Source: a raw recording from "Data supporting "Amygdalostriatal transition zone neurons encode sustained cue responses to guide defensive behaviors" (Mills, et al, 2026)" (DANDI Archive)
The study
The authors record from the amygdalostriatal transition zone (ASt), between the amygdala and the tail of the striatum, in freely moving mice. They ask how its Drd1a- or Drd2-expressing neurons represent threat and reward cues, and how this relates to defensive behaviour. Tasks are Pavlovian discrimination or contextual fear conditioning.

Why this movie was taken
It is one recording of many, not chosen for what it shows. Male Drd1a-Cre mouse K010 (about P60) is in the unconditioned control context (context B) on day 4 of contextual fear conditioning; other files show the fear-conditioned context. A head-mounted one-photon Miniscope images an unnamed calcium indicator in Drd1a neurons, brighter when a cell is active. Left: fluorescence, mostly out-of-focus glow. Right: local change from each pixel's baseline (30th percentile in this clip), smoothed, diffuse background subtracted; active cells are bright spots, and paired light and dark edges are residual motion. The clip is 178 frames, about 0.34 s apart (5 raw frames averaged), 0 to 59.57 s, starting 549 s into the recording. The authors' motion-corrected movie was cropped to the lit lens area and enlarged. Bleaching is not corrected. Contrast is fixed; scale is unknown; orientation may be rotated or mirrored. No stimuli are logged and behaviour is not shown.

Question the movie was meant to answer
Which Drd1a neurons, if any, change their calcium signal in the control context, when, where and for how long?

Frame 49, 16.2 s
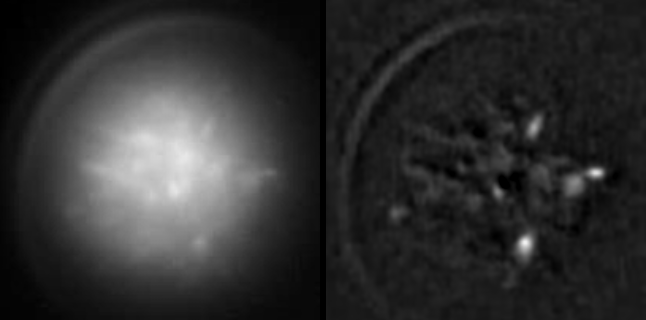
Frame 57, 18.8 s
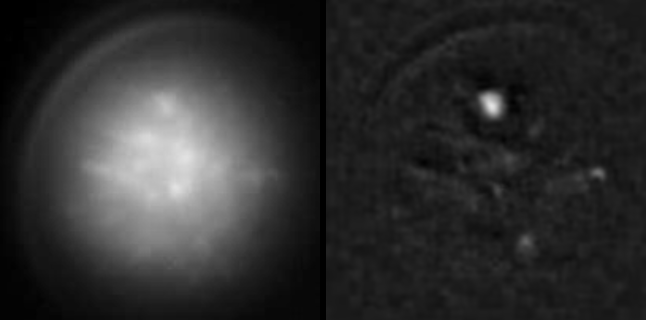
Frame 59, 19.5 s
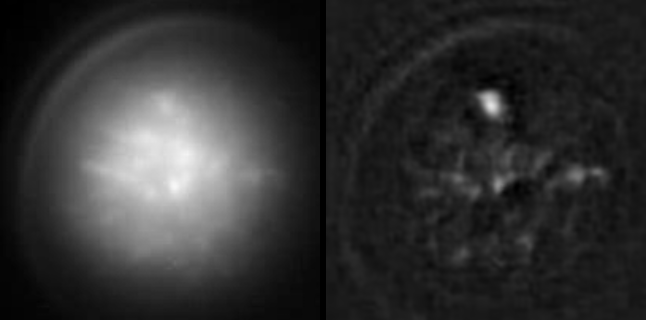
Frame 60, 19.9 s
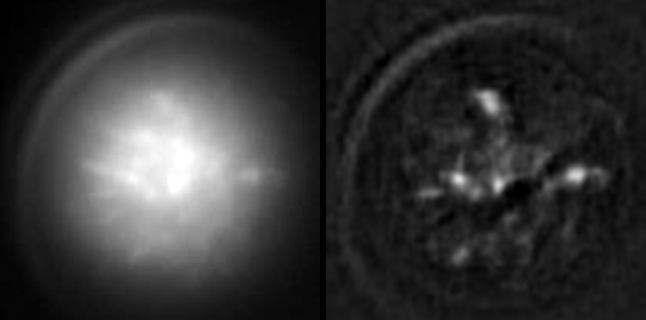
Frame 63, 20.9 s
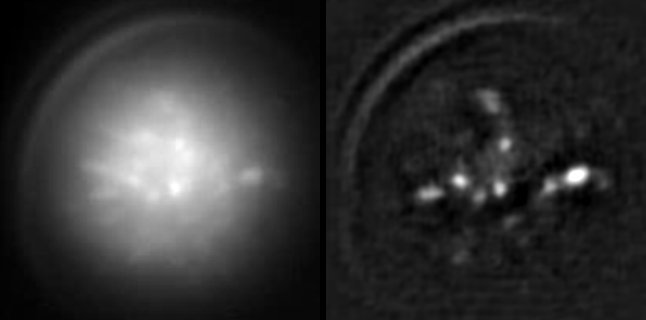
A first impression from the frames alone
The same chain of Drd1a sites is recruited as a set twice, about 8 s apart. Seen: the sites lit together at 11.8-15.1 s (elongated left cell, small cell beside the centre, central cell, two right-hand patches) lie at nearly the same places as those lit at 19.9-25.2 s, and in both bouts they fade together over several seconds. The far-left cell joins only the first bout and the left-of-centre cell is prominent only in the second. The notes describe both bouts but not that they share most members, nor that the members lie along one oblique band. Three sites in between (16.2 s) are mostly a different set. Inference: a reusable ensemble with common afferents, perhaps from axons running along the band or from a striosome-like compartment. An aligned chain could also reflect a fibre or vessel along which out-of-focus light and residual motion are shared, since the raw image has streaks in a similar direction.

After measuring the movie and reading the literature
Two bursts share four cells; reuse unproven
In a mouse in a safe chamber, four of 27 active spots in a deep brain region, lying almost on one line, lit up in two spells of activity about nine to eleven seconds apart, but they started one after another the first time, never gathered again in the minute watched, and two spells are too few to say they form a lasting group.

The first reader saw one chain of Drd1a sites recruited twice as a set. Part of this holds: 4 of 27 sites brighten in both bouts at the same places, 9-38 SD after correction for motion and local glow, and they lie almost on a line, as straight as 1% of all quadruples. The fifth, central site is doubtful and clipped.

The decisive test, demixed traces over the whole session with behaviour, could not be run. What I could test is divided.

Against a set: in bout one the four start over 2.3 seconds, among 12 active sites, three of the clearest well off the line. Bout two holds 7 of 27, the four within half a frame. Neither bout as a whole is aligned. When site rates and burst sizes are kept, the shared four are not unusual (2.5 expected, p=0.05-0.20 across thresholds). Outside the two bouts the four are uncorrelated (r=-0.01), and right patch and right cell never fire again. The four fade twice as slowly as other sites (2.7 against 1.3 s; 4 against 20 sites, p=0.002), so after each bout they are what remains to be seen. Why they fade slowly is untested.

For a set: over the clip the four correlate at 0.54, fifth of 17,550 quadruples, beating independently shifted data (p=0.027) and surviving removal of either bout or of glow. Had they been chosen beforehand, the burst-preserving test would give p=0.0025; since they were picked by eye, the fair comparison is the best quadruple of each shuffle, which does equally well (p=0.44). The straightness stays unexplained.

I withdraw my claim that bout two is a proven synchronous burst: without lens-rim detections it is marginal (p=0.086). Tissue shift and glow then suggest movement, but behaviour was not shown. The same mouse's conditioned-context clip shows no co-firing of the matched sites, weak evidence because it contains no burst. None of five other movies shows a repeated set beyond burst-preserving chance, one borderline.

The source paper's passages report unchanged activity between contexts and no such ensemble. The nearest paper, PMC12844889, describes co-active neighbouring D1 neurons at movement onset; PMC11057506 describes changing, unreliable subsets.

Chance overlap made conspicuous by slow decay is my best reading, about 60%; a small real ensemble about 25%. Two bouts from a one-minute excerpt of one mouse cannot decide between them.

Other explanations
(a) Small reusable ensemble with common input, about 25%. For: correlation rank 5 of 17,550, p=0.027 and 0.0025 as above; near-simultaneous start in bout 2; 1% collinearity. Against: 2.3 s stagger in bout 1; no correlation outside the bouts; no third recurrence; no burst-preserving family-wise significance; other equally good quadruples include the off-line upper-right site.
(b) Shared light or residual motion, about 5% for the four. For: motion and glow coincide with both bouts, and a static-contrast/motion model explains 37% of variance at frame 60. Against: staggered bout-1 onsets; survival of correction; the left static streak (+13 degrees) tilts opposite to the chain (-7 degrees). Out-of-plane motion was not testable.
(c) Branches of one neuron, about 3%. Against: different bout-1 onsets; separate later events. Not formally excluded, since overlapping sources are not demixed.
(d) Slow-decaying compartment or subtype such as a striosome, about 7%. For: the decay difference. Against: no marker; longer firing, expression, depth or neuropil could do the same.

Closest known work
Nearest: PMC12844889 (opened, passages): D1-pathway striatal neurons are spontaneously co-active, more so among near neighbours, peaking at movement onset. Same: D1 cells, calcium imaging, spontaneous co-activity. Differs: dorsolateral striatum, distance-dependent clusters, quantified with behaviour.
PMC11057506 (opened, passages): striatal neurons are recruited in changing subsets with low reliability; correlations weak and distance-independent; neuropil suspected behind reported clusters. Fits the chance reading best; dorsal striatum, sparse labelling.
PMC9897731 (opened, passages): D1 neurons in ventral tail striatum respond to movement onset; no recurring line of cells in passages read.
PMC5764569 (search abstract only): striosome and matrix imaging.
Left as new: only a suggestion of four near-collinear, slowly decaying sites sharing two bouts in this transition zone.

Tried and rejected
Independent-shift nulls (p=0.0002 overlap, p=0.027 correlation) kept as contrary evidence but not used to decide, because they destroy bursts. Burst-2 synchrony claim dropped after removing rim sites. Static brightening plus x/y motion explains 9-10% of variance at frames 34-36, 37% at 60, 15% at 67. Streak alignment: coherent only at left. Cross-context registration worked (r=0.80; control sites showed events), yet the missing co-firing is weak evidence. Processing: baseline subtraction, smoothing over 3 frames and 12 px background subtraction shape the change panel, so traces were remade from the raw-intensity panel, itself 5-frame averaged and 8-bit. Averaging sets a 0.34 s limit on bout-2 simultaneity; the 59.6 s excerpt could by itself make a rare coincidence look like a pattern; one-photon projection can place cells of different depth on one line.

